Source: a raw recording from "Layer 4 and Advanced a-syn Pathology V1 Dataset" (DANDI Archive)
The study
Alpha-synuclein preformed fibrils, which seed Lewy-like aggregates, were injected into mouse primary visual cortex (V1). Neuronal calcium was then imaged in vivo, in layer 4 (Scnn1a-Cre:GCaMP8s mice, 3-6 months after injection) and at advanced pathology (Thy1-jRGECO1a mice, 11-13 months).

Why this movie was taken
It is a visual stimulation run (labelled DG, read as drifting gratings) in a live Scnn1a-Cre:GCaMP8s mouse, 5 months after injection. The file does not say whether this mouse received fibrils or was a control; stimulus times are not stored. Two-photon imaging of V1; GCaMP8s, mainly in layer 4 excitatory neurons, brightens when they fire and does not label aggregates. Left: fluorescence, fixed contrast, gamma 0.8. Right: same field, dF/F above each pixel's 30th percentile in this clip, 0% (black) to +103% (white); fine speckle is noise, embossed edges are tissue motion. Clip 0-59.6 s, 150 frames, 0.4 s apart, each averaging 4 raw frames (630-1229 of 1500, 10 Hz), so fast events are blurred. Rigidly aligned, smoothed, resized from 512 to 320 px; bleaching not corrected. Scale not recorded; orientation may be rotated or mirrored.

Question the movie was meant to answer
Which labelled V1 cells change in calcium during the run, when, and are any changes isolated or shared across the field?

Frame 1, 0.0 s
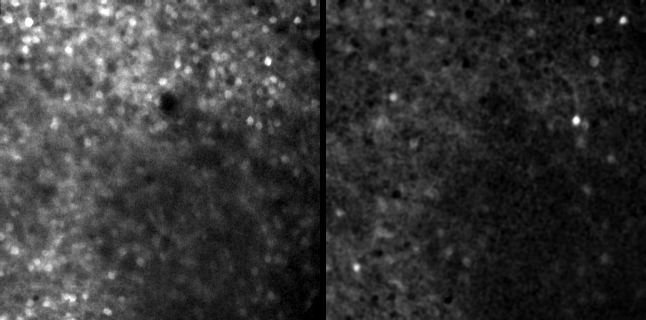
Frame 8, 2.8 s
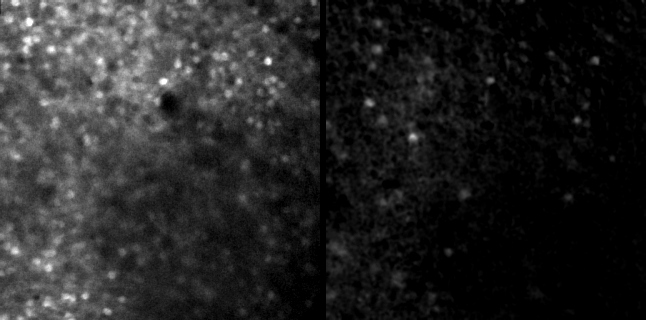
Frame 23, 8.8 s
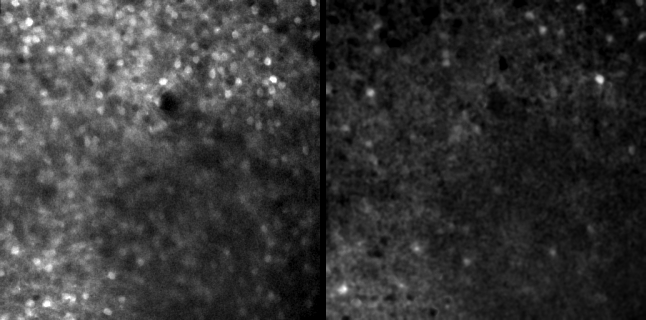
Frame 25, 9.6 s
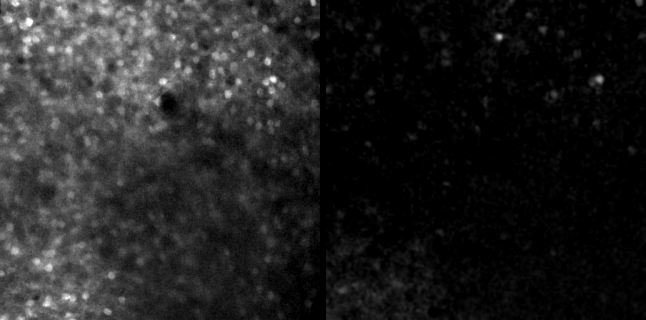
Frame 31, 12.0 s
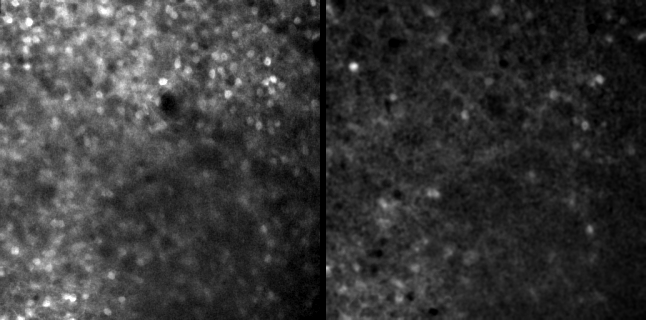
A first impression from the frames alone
Active sets change in slow blocks of about 20 s, and cells active in one block become dark profiles in another. Seen: the left-hand cell is bright at 0.0, 11.6-20 and 50.8-59.6 s. At its position there is a dark profile at 23.6, 24.4, 34.0 and 47.6 s, while the surrounding neuropil is raised. The cell beside the vessel is bright at 1.6-8.4 s and dark at 37.2-41.6 s. The small cell shows the reverse order: it is dark at 11.6-12.0 and 16.8 s, then bright at 30.4, 34-46.8, 50.8 and 56-59.6 s. The notes treated dark profiles only as resting cells. Here the same cells alternate between bright and dark, on a scale far longer than the 4 s rhythm or GCaMP8s decay. Inference: this could be a change of network or arousal state, active suppression of some layer 4 cells while others fire, or a slow axial focus shift that swaps which somata are sampled. Tissue motion at 19.6-24.4 and 46.4-46.8 s sits near both block borders, so focus is a serious rival. Against a simple two-plane swap, the small cell stays active after 50 s together with the left-hand cell.

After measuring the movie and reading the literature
Some visual cortex cells respond for 20 seconds
In the middle of this one-minute recording about a quarter of the detected mouse visual cortex cells became more active for roughly 20-25 seconds and then stopped; whether a second group truly goes quiet in exchange is not shown, and the cells that looked dark were resting against a brighter background.

The tests that would decide the cause cannot be run: stimulus times, running, pupil and a z-stack are missing. Two tests also came out against the first reader's finding, and against my own first report. Cells lowered in the middle block number 28 of 237, about what shifted traces give (26.6), and when the raised cells are left out no significant return of the earlier pattern remains. A swap between two groups is therefore not shown.

What stands is narrower. Between about 23 and 48 s, 96 of 237 cells are raised above both earlier and later activity, against 41 expected from shifted traces; 60 of them pass singly. Of 75 cells chosen on one set of frames, 69 were higher in held-out block frames than in held-out early frames, and 73 higher than late. The population block exceeds a null that had the same freedom to choose its borders (0.245 against 0.124), and holds without saturated cells and without neuropil subtraction. The neuropil rings alone do not show it significantly. Raised cells lie among unraised ones and carry more of the 4 s rhythm in the block. Only two of the five named cells follow it; the small cell turns on and stays on, the upper-left cell has one event and the vessel cell mostly falls.

The dark profiles are resting cells. At the listed frames each soma is at or near its own floor, and over all cells that floor hardly changes with neuropil. The display subtracts a 30th percentile and clips at zero, which makes such cells black. Active suppression is not supported.

Could processing have made the block? Averaging four frames blurs 0.4 s and cannot create 20 s. Display clipping flattens the upper cell's plateau, but unsaturated cells keep the block. The excerpt is 60 of 150 s, so recurrence is unknown. Focus is the open optical rival: voids that cannot fire show a weak block at the same time, and vessel edges are slightly sharper. Void changes are about a tenth of those in cells, smaller than a simulated 5% mix of another plane. A drift may contribute but probably does not make the block.

The cause is inferred only. A grating parameter these cells prefer and a behavioural state are about equally likely. Motion is high at both borders and low inside, but an equally still period at 5-19 s lacks the raised set, and no common schedule was found in the same-mouse pair. None of five other movies shows the block. The nearest opened paper, PMC5030095, already reports state-dependent responses in V1 excitatory cells, including layer 4. What is left is one example, cause unknown, with no bearing on fibrils.

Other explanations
1. Focus shift (about 20%, raised after rechecking). Against my reading: dark voids, which cannot fire, show a weak block at the same time (local-normalised 0.074 vs null 97.5% 0.042; 0.056 vs 0.046 for 67 voids >10 px from any detected cell; with ring regressed out, at the limit, 0.020 vs 0.019 and 0.020 vs 0.020). Void PC2 tracks cell PC1 (|r| 0.94) and far voids change more mid-outer (0.0129) than late-early (0.0085). Quiet-pixel similarity falls slightly between blocks (0.946-0.947 vs 0.953-0.958), and vessel edge gradient is 0.389 in the block vs 0.362 and 0.365. Sharpness peaks near 34 s. Against focus: void change is SD 0.014 against 0.160 in cells, below a simulated 5% mix of another plane (0.019); vessel area 418, 430, 422 px; resting images correlate 0.980-0.987 between blocks and 0.975-0.984 within. Light spread from bright cells would also give weak void changes. A small drift may add to the block but is unlikely to make it. No z-stack exists to test it.
2. Active suppression (about 3%). Lowered count is near chance and cells do not go clearly below their floor.
3. Display. The 30th-percentile baseline clipped at 0%, with raised neuropil, makes resting somata black. This explains the dark profiles, not the block.
4. Chance drift. Rejected for the raised set; not rejected for the lowered set or most named pairs.
5. Fibril effect. Not testable; treatment unknown, block in 1 of 6 clips.

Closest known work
Nearest: PMC5030095 (passages read). Two-photon imaging of layer 2/3 and layer 4 V1 neurons; during visual stimulation 47% of layer 2/3 excitatory cells respond to locomotion, and in darkness about 10% of layer 2/3 excitatory neurons decrease; layer 4 was similar. Same: a subset of excitatory V1 cells changes response with state. Differs: movement was measured there, not here. What is left as new: only one 20-25 s example in Scnn1a:GCaMP8s cells, cause unknown.
PMC6971207 (passages read): Scnn1a layer 4 cells adapt within a session; one-way and stimulus-specific.
PMC8643497 (passages read): fibril-seeded mice, layer 2/3 somatosensory cortex, more activity and whisking-linked synchrony; no slow blocks in the passages read.
PMC8397750 (not opened; abstract opening only): V1 movie responses with variable gain across weeks.

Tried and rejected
My first report called this a swap with a partial return. Rejected after a check: lowered cells are near the chance count, and the return contrast disappears when the raised cells are removed.
Shared stimulus schedule: not found in the same-mouse pair or by 20 s tiling. Two early DG pairs exceed their shift nulls (0.40 vs 0.32; 0.54 vs 0.48) and a third slightly (0.497 vs 0.460), falling to 0.10-0.15 with lag removed, so a weak common schedule there is not excluded.
Negative correlations as proof of antagonism: 3.5% of pairs below -0.4 against 2.4% in shifts, and an excess in all 6 movies.
Full exclusion of focus: not achieved, because voids show a weak block.
Cannot be run: stimulus-aligned, behaviour-aligned and z-stack tests, or a treatment comparison.

